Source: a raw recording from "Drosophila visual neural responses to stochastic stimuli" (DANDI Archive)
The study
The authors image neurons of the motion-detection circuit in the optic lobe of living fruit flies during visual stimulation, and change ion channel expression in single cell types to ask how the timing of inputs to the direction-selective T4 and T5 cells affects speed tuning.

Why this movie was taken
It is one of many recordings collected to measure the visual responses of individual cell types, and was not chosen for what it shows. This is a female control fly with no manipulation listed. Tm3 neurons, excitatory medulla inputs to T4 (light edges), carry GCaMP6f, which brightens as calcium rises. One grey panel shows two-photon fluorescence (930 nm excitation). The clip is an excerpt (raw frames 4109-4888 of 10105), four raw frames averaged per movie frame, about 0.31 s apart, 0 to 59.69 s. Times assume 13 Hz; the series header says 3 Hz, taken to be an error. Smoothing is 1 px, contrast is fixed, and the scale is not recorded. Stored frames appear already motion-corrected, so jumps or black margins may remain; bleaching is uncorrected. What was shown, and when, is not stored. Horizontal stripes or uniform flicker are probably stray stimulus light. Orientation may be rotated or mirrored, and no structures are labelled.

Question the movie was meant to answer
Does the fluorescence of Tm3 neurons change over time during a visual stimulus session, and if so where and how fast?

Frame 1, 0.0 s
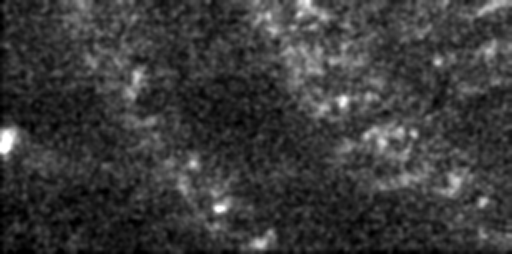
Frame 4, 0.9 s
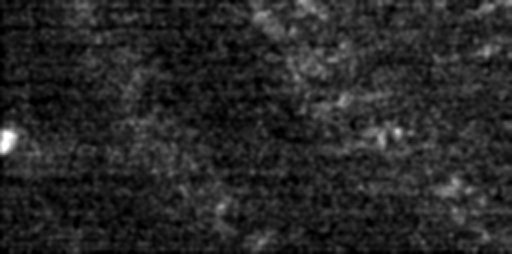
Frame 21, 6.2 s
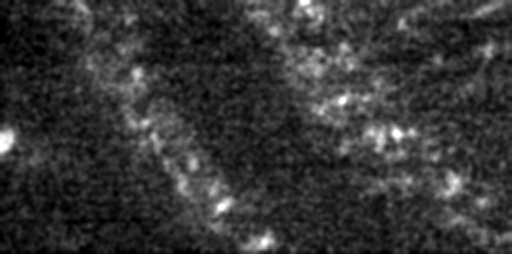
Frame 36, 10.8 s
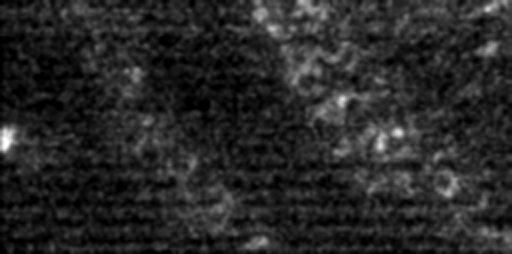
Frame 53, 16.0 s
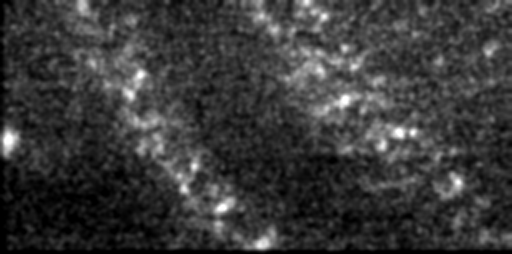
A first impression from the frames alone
Stray light may hold a line-by-line record of the missing stimulus. Seen: during active phases the haze has nearly horizontal boundaries that cross bands and empty tissue alike (8.3, 10.2, 26.8, 27.4, 30.5, 48.3 and 49.2 s), and they move from frame to frame. Known: in a raster scan, vertical position within a frame corresponds to time. Inference: the haze edges are luminance changes caught during scanning, so the background of each raw frame may encode display brightness faster than the frame rate. That could recover stimulus timing that is not stored and allow an estimate of Tm3's light-to-calcium filter. It would give global light only, not the spatial pattern, and the four-frame average here blurs it.

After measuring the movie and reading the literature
Stray screen light records the unsaved stimulus
Light leaking from what is most likely the fly's display is written line by line into the image background, and in three of six recordings it clearly shows a randomly changing brightness held for about 33 milliseconds at a time, so part of the unsaved stimulus timing survives in the images.

The decisive tests, unaveraged frames and a stimulus log, could not be run. One part of my first reading failed: the stripe epochs are not steady grey.

What is seen. In the main Tm3 recording, neurite-free tissue brightens and darkens in straight horizontal slabs. Zones on either side of the inner band share the same row profile within a frame (r = 0.86; shuffled about 0), with no row offset over ~170 pixels. Calcium in out-of-focus cells cannot draw such edges. In 15982188 (1 of 6 movies) the background drops from ~115 to ~43 at ~55 s while terminals stay visible, as if the display went off.

The haze has a stimulus-like clock. Correlation between lines falls linearly and is lost at 36, 34 and 34 ms in 3 of 6 movies, from two flies. Simulated 30 Hz light passed through the same averaging gives 27-34 ms; 60 Hz gives 16-19 ms. The other three movies, with neurites in the background, gave 42, 25 and 52 ms, and two of them exclude 33 ms. In the main movie, brightness sits at five levels weighted 0.07, 0.24, 0.39, 0.24, 0.06, as averaging four frames of a fair two-state light predicts; graded light does not do this in simulation. Two other movies did not resolve levels, though 15982982 probably should have.

Between haze epochs lie ~5 s of fine stripes at ~180 Hz, cycling every ~10 s in 5 of 6 movies. Their phase is lost over 31-35 ms in 4 of 4 movies tested, and they keep 6-7% of the slow variance. Averaging, jitter and row shifts do not do that to a steady pulse train. Low-contrast flicker at the same rate, or dithered grey, would fit; I cannot tell which.

Tm3 band fluorescence, background removed row by row, follows earlier light with positive sign in 3 of 3 movies (z 4.1-4.5), as expected for an ON cell. Its latency is not recovered: a simulated 90-ms peak came back as 180 ms, and a free fit showed acausal lobes.

What is inferred: that the source is a projector, that the flicker is full-field, and that raw frames would yield the sequence.

Novelty is modest. PMC6823504, opened, used ~13 Hz frames, 0.6 ms lines and binary flicker, and subtracted "mild bleed-through". PMC7899518 shows raster stripes from modulated light. The record names stochastic stimuli; the source paper could not be opened. What remains is a tool: bleed-through as a log of the missing stimulus, and a warning to subtract background by row. It is not a new fact about Tm3.

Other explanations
1) Laser power or detector drift: would scale the tissue and have no light-off state; against it, checks and the discrete levels. ~2%. 
2) Out-of-focus calcium: would be smooth and anatomy-shaped; cannot give zero-offset straight edges changing in milliseconds. Probably adds to 15982754, 15983220 and 15982700, and to the frame-lag correlations of 0.14-0.20 in 15982982 and 15982188. ~2% for the main effect. 
3) Processing (four-frame averaging, motion shifts, 2x enlargement, smoothing): simulation shows these do not destroy 180 Hz coherence or change 60 or 120 Hz light into a 33 ms hold. Averaging does create the five levels, but only from two-level light: Gaussian or uniform light gave 1-3 components. ~1%. 
4) Display light with graded rather than binary values. Against: main histogram. For: 15982982 has a spacing/noise of 3.8, where simulation usually finds five components (5 of 6 at ~3.2), yet BIC preferred 2; 15982188 (2.9) is borderline and preferred 1. ~15% for main. 
5) Spatially patterned light of which the detector sees the sum: not excluded; two-level sums make it less likely. ~10%.

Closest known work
Nearest: PMC6823504 (Mano et al. 2019, slow frame rate imaging to extract fast receptive fields), opened. Same: fly medulla (Mi1), ~13 Hz frames at 0.6 ms per line, full-field binary stochastic light, line timing used for fast filters, and "mild bleed-through from the visual stimulus was subtracted" in line scans. Differs: known stimulus at 120 or 60 Hz; bleed-through is removed, not read out, in the passages read (Supplementary Notes on alignment not available). 
PMC7899518, opened: a 20 Hz modulated light makes raster stripes coinciding with light-on times, on beads, treated as a nuisance. 
PMC7515906, opened: filters to reject bleed-through in fly two-photon imaging. 
PMC13211874, opened: a 100 Hz LightCrafter in fly imaging; set-up only. 
Left as new: using the bleed-through as the record of an unsaved stimulus, and the measured ~33 ms redraw in these files.

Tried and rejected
Steady grey with rigid 180 Hz pulses in stripe epochs: my first reading, rejected by coherence loss over 31-35 ms in 4 of 4 movies. Regularised light-to-Tm3 filter: acausal lobe near -100 ms and ~300-ms ripples. Single-lag model: sign usable, latency not. Repeated noise sequence between epochs: correlations 0 to 0.8 against a null 95% of ~0.62, no consistent repeat. Five levels in 15982188 and 15982982: not resolved. BIC as an exact level counter: simulated binary light gives 5-7 at low noise, so it separates discrete from graded light but does not count levels. 33 ms hold in 15982754, 15983220, 15982700: not clean. ~10-s stripe cycle in 15982700: not above chance. Unaveraged frames and photodiode trace: not available.

